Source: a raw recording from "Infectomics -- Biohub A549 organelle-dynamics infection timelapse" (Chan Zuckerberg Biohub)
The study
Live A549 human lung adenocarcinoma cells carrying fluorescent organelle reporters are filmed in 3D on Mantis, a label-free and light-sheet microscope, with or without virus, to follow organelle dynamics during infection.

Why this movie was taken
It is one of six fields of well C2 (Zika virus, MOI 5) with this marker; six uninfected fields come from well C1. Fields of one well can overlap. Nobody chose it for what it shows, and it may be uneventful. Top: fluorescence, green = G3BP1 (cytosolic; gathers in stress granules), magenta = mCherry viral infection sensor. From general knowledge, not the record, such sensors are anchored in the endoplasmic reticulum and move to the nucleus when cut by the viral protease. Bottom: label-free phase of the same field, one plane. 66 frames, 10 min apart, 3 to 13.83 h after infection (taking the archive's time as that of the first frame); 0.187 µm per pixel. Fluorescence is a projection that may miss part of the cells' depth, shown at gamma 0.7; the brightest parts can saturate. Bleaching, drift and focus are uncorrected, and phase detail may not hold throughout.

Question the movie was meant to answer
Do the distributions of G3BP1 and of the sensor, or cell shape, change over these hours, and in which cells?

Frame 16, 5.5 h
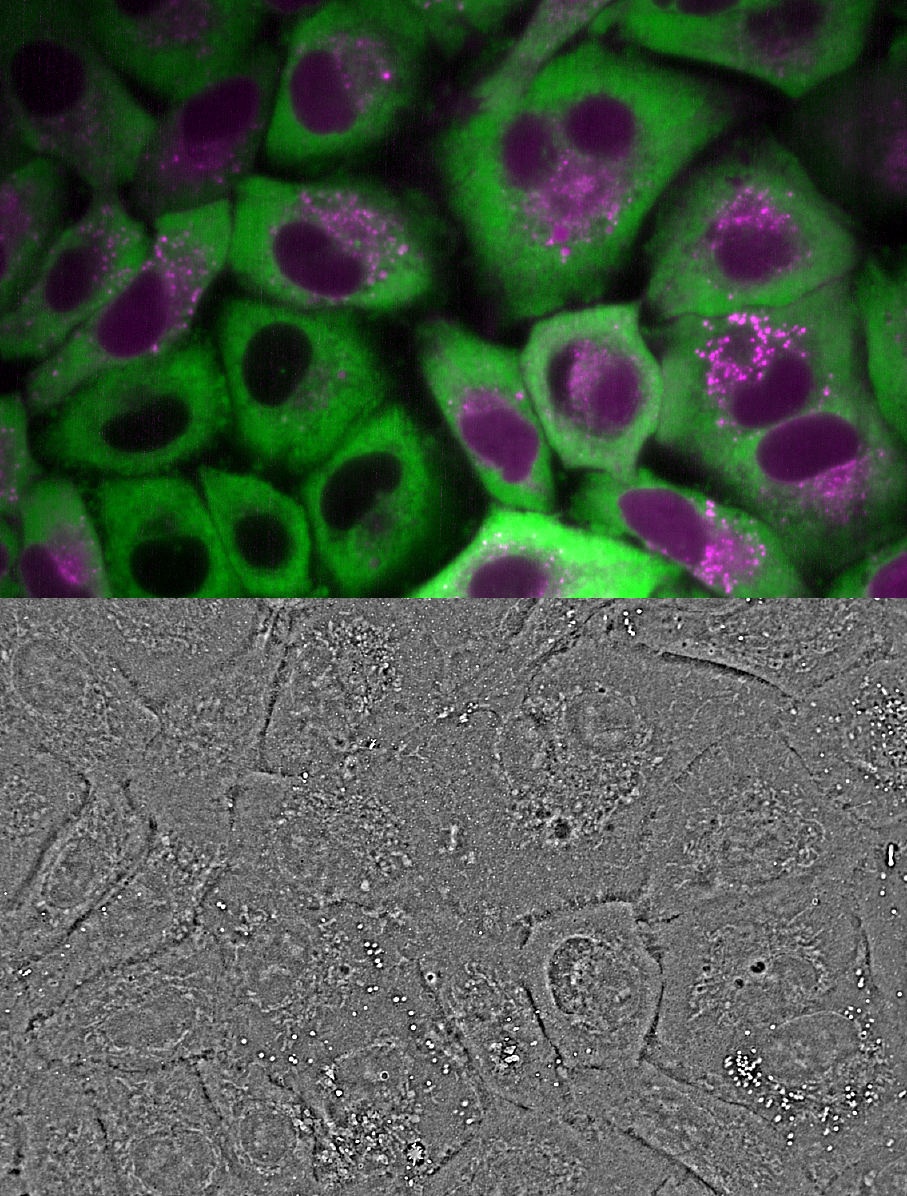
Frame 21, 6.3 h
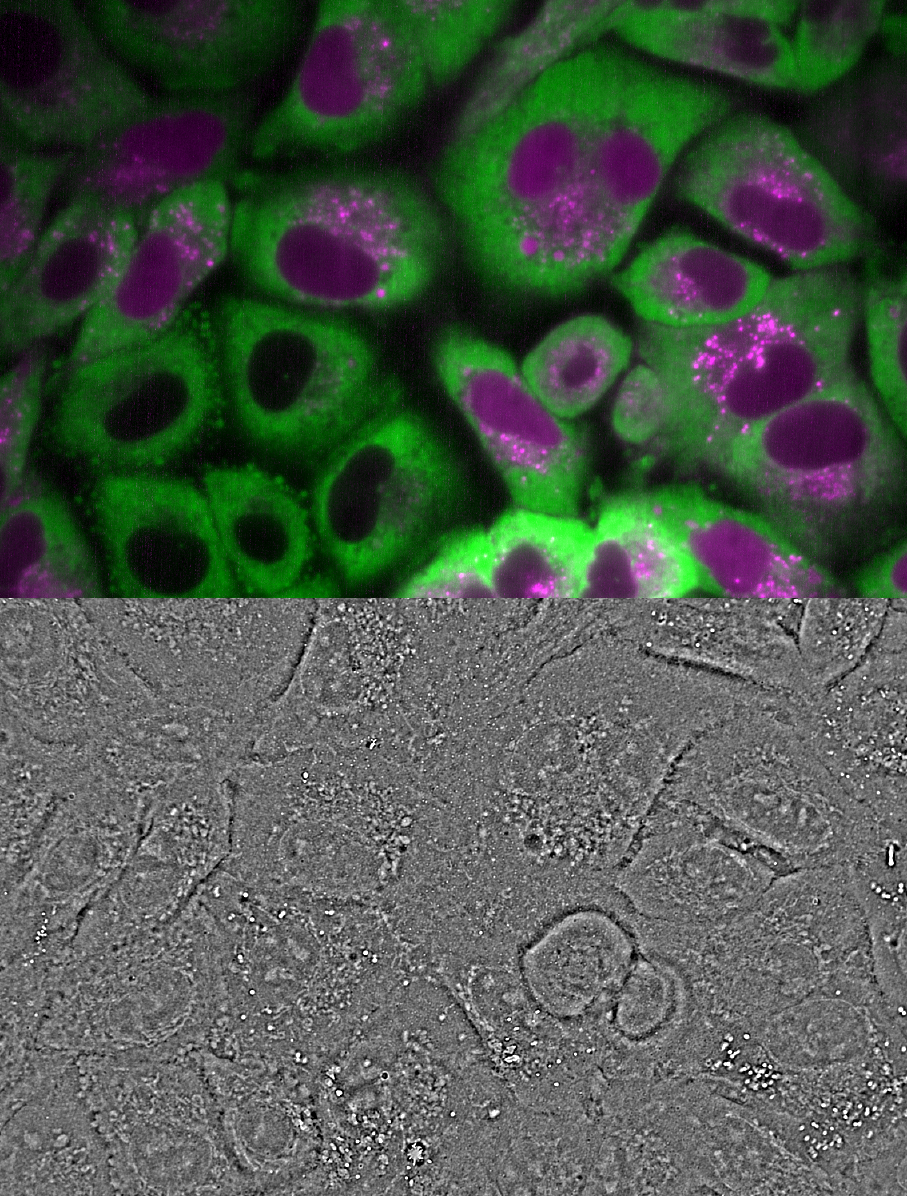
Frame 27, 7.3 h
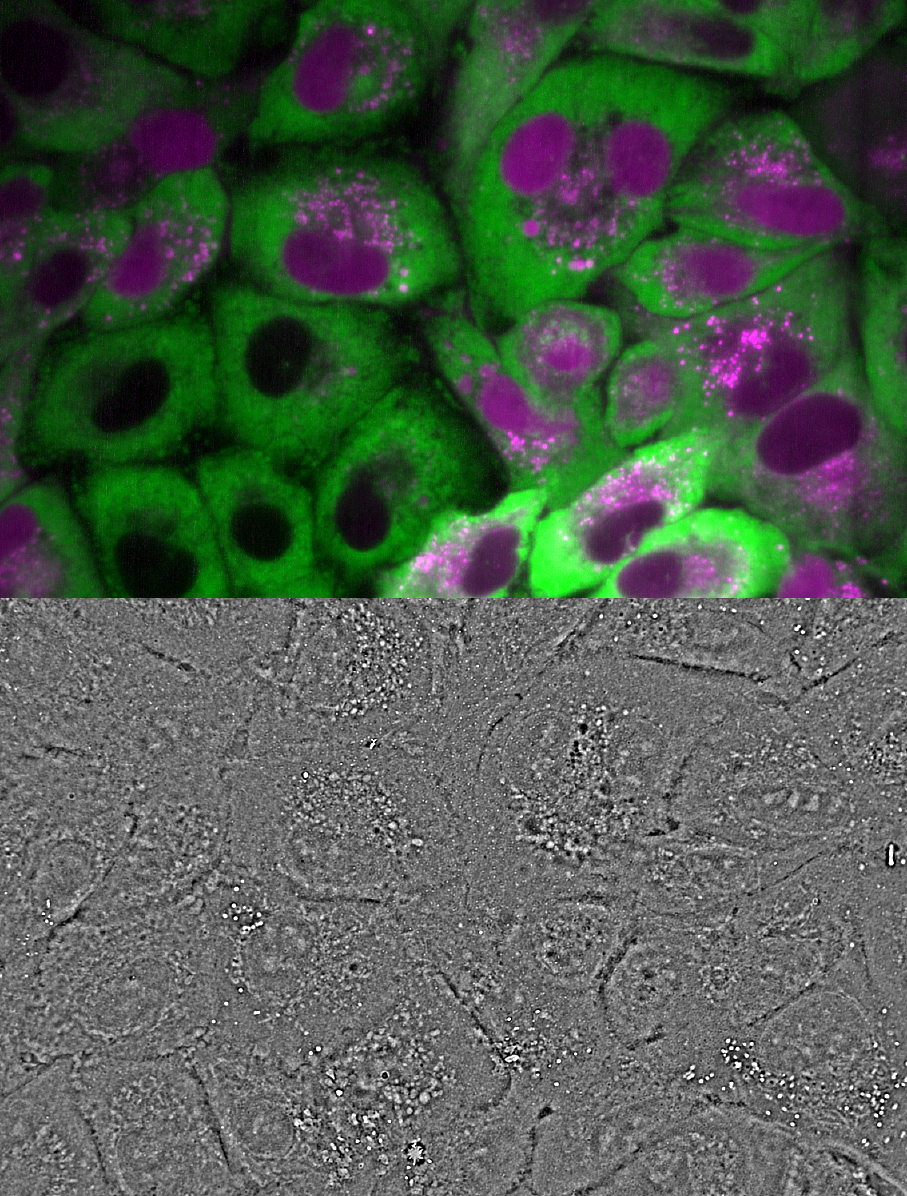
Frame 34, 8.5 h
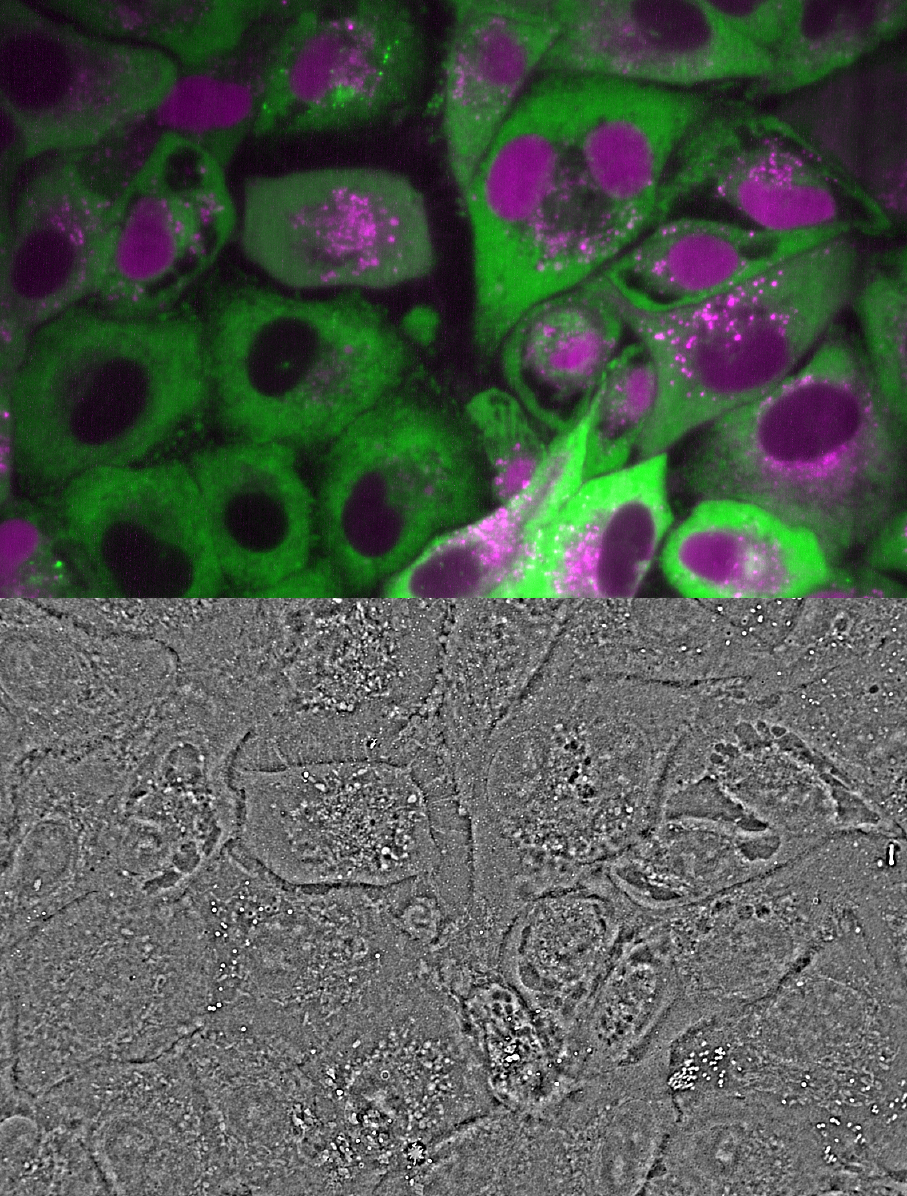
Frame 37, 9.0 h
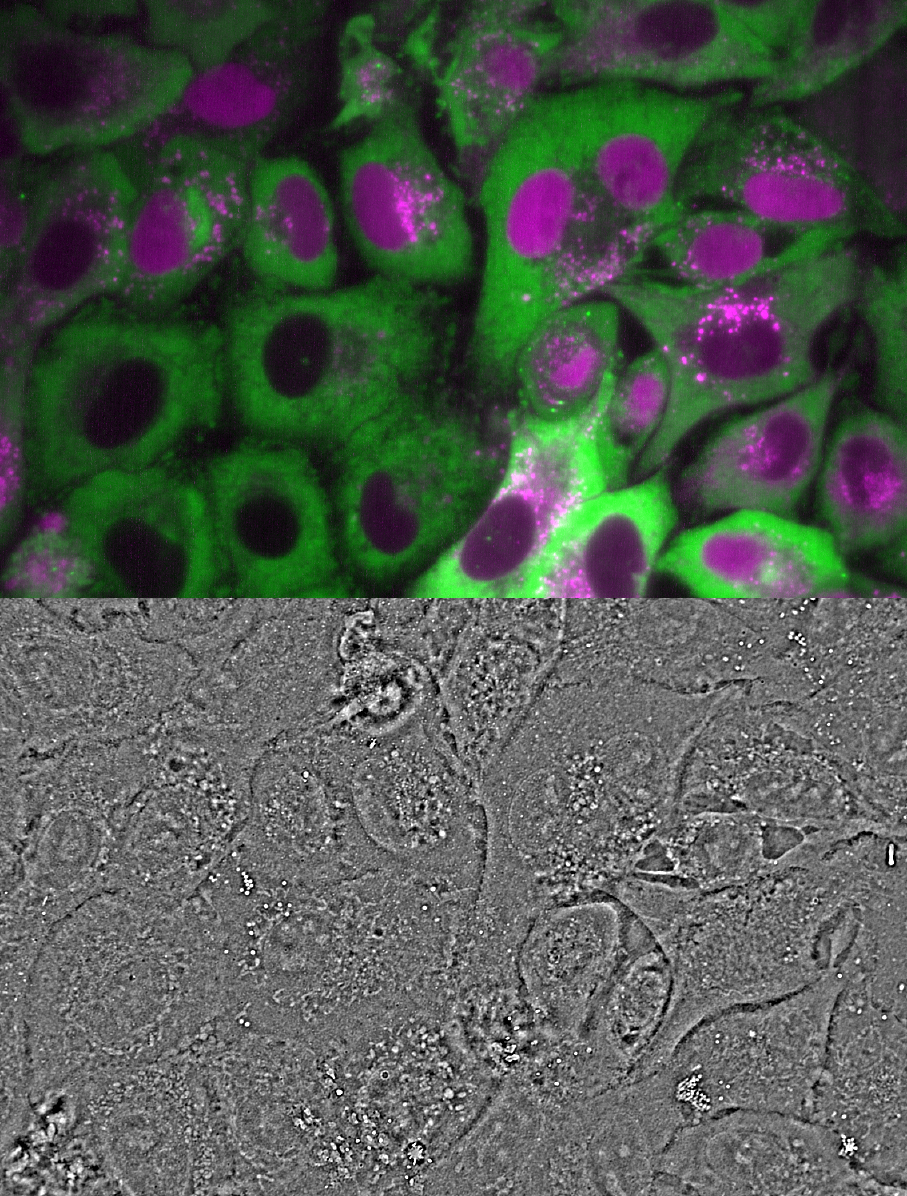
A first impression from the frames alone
Slow, cell-by-cell sensor transfer to nuclei, with two nuclei in one cytoplasm rising together. Seen: nuclear sensor climbs for hours in some interphase cells and stays flat in others in the same frames. In the binucleate cell both nuclei brighten together while the cytoplasm loses sensor. Known: cleavage of an ER-anchored sensor should release mCherry for nuclear import. Inference: two nuclei rising as a pair suggest that cytoplasmic release, not nuclear state, sets the timing. A visible start near 5.5 h seems early for a detectable flaviviral protease signal, so onset time deserves testing against the archive's time stamp.

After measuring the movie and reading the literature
Zika sensor fills both nuclei of one cell
In Zika-exposed lung cells a red infection sensor starts moving into the nucleus about five hours after infection in some cells but not others, and in the one cell with two nuclei that was followed both begin to fill at about the same time while the cytoplasm empties.

Not tested, and not testable here: whether the Zika protease is what cuts the sensor. That needs an NS3 stain, an inhibitor, a protease-dead virus or an uncleavable sensor. The reader's stronger claim, that cytoplasmic release and not nuclear state sets the timing, is not established.

What is seen is clear. An instrument artefact had to be removed first: the red background steps down at 5.33 h and up at 8.33 h in all six movies measured. It lies beside the reader's starting frame, but it is small and lowers the signal. Varying the correction moves onsets by no more than 0.12 h. After correction the two nuclei of the single binucleate cell start at 4.96 and 5.00 h and climb about five- to eightfold by 11 h. They start together but do not stay equal: one becomes up to 1.6 times the other. Three other cells in the field start at 4.96, 5.08 and 5.79 h. The large lower-right cell stays flat, divides, and both daughters still have dark nuclei at 13.8 h.

In the binucleate cell the nuclear share of red signal goes from 15% to 58% between 4.8 and 8.2 h while the summed signal falls 5% by 7.7 h and 18% by 8.2 h. That suggests redistribution, within the limits of one cell, a projection that may miss depth, and a hand-drawn outline whose area shrinks.

Both other infected fields opened show the rise. Nine tracked cells in three fields have onsets between 4.6 and 5.8 h. By eye none of three uninfected fields shows it.

Does sharing a cytoplasm synchronise nuclei? The evidence does not show it. The binucleate gap of 0.04 h is no smaller than that between it and an unrelated neighbour, and one sister pair differs by 0.6 h. An earlier fit that gave exactly equal sister onsets was an edge effect of the fit and is withdrawn. An abutting pair that looked like a second binucleate cell proved to be two cells, because one rounds up for division alone.

The plain reading is sensor cleavage in infected cells, about 90% likely, with the protease inferred. There is no source paper. The nearest opened result is the FlavER reporter, where dengue-infected U2OS cells showed a linear nuclear rise from about 8 h and mock cells none (PMC9640912). What is left as new is Zika in A549 cells, an earlier start that rests on the archive's time stamp, and one cell with two nuclei. This is a working sensor, well seen, and ordinary.

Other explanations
1. Black-level step at frame 15: real, but it lowers signal, is far smaller than the rise (19 against about 150-480) and hits uninfected fields equally; onsets barely move when it is varied. Under 2%.
2. Mitotic release: several responders had just divided (upper-right, P and Q pairs), but the binucleate, left and upper-left cells rise without dividing, and 2 of 2 daughters of the lower-right cell stay dark. Under 3% as the general cause.
3. Non-viral cleavage in dying cells: several responders later round up, but the rise comes hours earlier and uninfected fields lack it. About 5%.
4. Projection, focus or thickness: the projection may miss cell depth, so rounding or movement in z could brighten a nucleus, and could explain B1/B2 inequality. It does not easily give a matching cytoplasmic loss. About 3%.
5. Non-responders uninfected, or infected with incompetent sensor: cannot be told apart.
6. The 5 h onset is a time-stamp offset: cannot be excluded from the images.

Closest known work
PMC9640912 (opened): FlavER, an ER-anchored NLS reporter cut by flavivirus NS2B3. In DENV-infected U2OS cells (MOI 10, synchronised; 23 infected, 12 mock) nuclear signal rises linearly from about 8 h, half-maximum about 14 h, with no rise in mock cells; ZIKV protease is tested by expression. Its Fig. 7 caption describes the same kind of single-cell curve. Same: slow near-linear rise, flat uninfected cells. Left as new: Zika in A549, an earlier onset (subject to the time stamp), one binucleate cell.
PMC5671993 (opened): HSV-1 gene-expression onset varies by over 3 h between cells with the common protocol, and higher MOI tightens it. Same: single-cell onset timing. Differs: virus and readout.
PMC5697845 (abstract only): DENV NS3-cleaved NS4B-NS5 sensor releasing Cre to the nucleus.
PMC11614287 (abstract only): protease reporters with several flavivirus proteases, including Zika, in mosquito cells.

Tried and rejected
Pair onsets of a check (4.83/4.83 and 6.33/6.33 h) and 5.67 h for 'Cen' sat on the first value the fit allowed, so they were not measurements. Tracks were extended and refitted in a check: Q 5.21 and 4.62, P 6.38 and 6.25, 'Cen' (now Lo) 5.17, its neighbour Up 5.67. P2's early seed had also lain on vesicles. The P mother's track is noisy (87-231) and its fit is not used. Automatic segmentation found only 91-154 nuclei per movie over 22 frames, with false hits; it gave ratios over 1.5 in up to 24-27% of early infected detections in C_2_000000 and of one uninfected window in C_1_000001, so it is coarse support only. Fits on flat cells are meaningless. 'Flat' in C_2_000000 jumps to a neighbour for two points and is not counted. The bright pair saturates after about frame 20. The C_1_001001 side-by-side nuclei have a line between them and may be two cells, so they are not a proven binucleate control. Field overlap was judged by eye.

